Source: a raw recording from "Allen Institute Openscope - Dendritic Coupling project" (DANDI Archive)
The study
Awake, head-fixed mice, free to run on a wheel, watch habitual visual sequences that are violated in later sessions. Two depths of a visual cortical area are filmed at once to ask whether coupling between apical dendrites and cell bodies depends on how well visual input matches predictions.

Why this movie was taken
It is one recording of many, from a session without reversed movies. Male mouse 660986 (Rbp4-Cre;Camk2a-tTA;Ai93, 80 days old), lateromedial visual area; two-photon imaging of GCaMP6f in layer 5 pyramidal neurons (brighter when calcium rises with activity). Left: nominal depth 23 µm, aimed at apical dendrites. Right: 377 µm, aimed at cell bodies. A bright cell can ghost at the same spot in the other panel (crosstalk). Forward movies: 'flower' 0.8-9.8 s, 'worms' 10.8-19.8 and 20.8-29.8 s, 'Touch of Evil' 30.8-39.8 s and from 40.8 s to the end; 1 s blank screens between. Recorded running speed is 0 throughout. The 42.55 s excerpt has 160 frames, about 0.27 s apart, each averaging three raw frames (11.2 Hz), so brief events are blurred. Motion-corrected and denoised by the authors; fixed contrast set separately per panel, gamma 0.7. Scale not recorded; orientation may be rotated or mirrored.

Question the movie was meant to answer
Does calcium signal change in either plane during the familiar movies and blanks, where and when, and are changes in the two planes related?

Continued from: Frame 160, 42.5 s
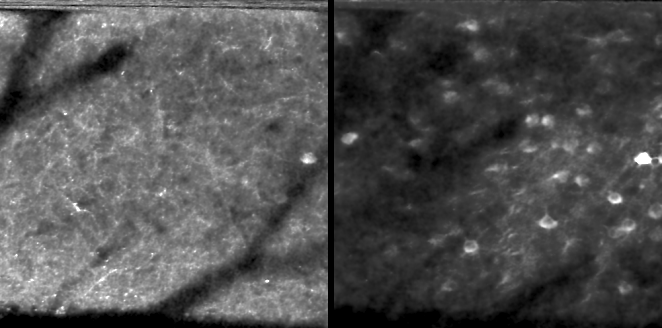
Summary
Layer 5 pyramidal neurons receive largely local and feedforward input around the soma, and much feedback from other areas on the layer 1 tuft. In other work, back-propagating and dendritic calcium spikes link these compartments. Here, early somatic decay (0-1 s) was followed by sparse, staggered firing during the flower movie, with a quiet spell near 5 s and a strong somatic burst at 8.8 s. The two worms showings then recruited many of the same cells and neurites at the same moments: an onset group (11.2 and 21.1 s), an oblique superficial branch pair (14.2 and 24.4 s), rows of puncta (16.1-16.3 and 26.2-26.5 s) and several deep cells in between. Separated superficial branches lit together at 24.1-24.4 s with a curved deep process, and at 29.2-29.7 s with a burst in one twin soma. Early in 'Touch of Evil' (31.3-32.4 s) several somata and widespread puncta fired. The far-border soma burst at 33.5 and again at 42.3-42.5 s, both times with the same forked segment, punctum and lower-edge branch. Activity mostly cleared between events, as expected when spiking stops and calcium is extruded.

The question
Largely answered for timing, only partly for coupling. Calcium changes in both planes during all three movies, in scattered, mostly asynchronous cells and neurites. Blanks are mostly quiet, apart from two somata rising around the 29.8 s offset and activity from 40.4 s. Stimulus locking is clear for worms. Of 13 deep sites active in both showings, 10 peak within about half a second of the same movie time (about 3 expected by shuffling), while different movies give no excess. Few superficial sites can be tested, but most agree. The short restart of 'Touch of Evil' does not repeat its opening activity. The planes change together at 24.1-24.4, 29.2, 33.5 and 42.5 s; the repeated far-border pairing is the strongest evidence for a relation. Many bursts lack a tuft counterpart, blobs directly above bursting somata are probably crosstalk, and no branch can be traced to its soma. In V1, nearly all tuft events had a somatic partner, while about 40% of somatic events faded before the distal tuft [PMC6974354]. By that measure, unpaired somata are expected, and unpaired tuft branches probably belong to somata outside this deep plane.

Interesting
1. Worms drives a repeatable sequence of different cells, whereas 'Touch of Evil' begins differently each time. Sparse episodes precise in movie time are known from layer 2/3 of V1 [PMC8397750]. Confidence is high that worms timing repeats, low for why the movies differ. Eye position or internal state could matter; many repeats with pupil tracking would test this.

2. The far-border soma's weak early rise near 41.7 s has no tuft partner, but its strong step at 42.3 s does, as at 33.5 s. Strong bursts may be needed to carry calcium into the tuft. Confidence is moderate for recurrence, low for cause. Single-cell labelling and faster imaging would establish identity and order.

3. Rows of superficial puncta light together at 16.3, 23.5 and 26.2 s, and a wide scatter of puncta at 32.1 s, without bright deep matches. They may be varicosities of cortical axons in layer 1, where axons from indicator-expressing cells are known to fluoresce [PMC10244179]. This plane may therefore report axonal output as well as tuft activity. Confidence is moderate that the signals are real, low that they are axonal. Axon-targeted GCaMP or reconstruction could test this.

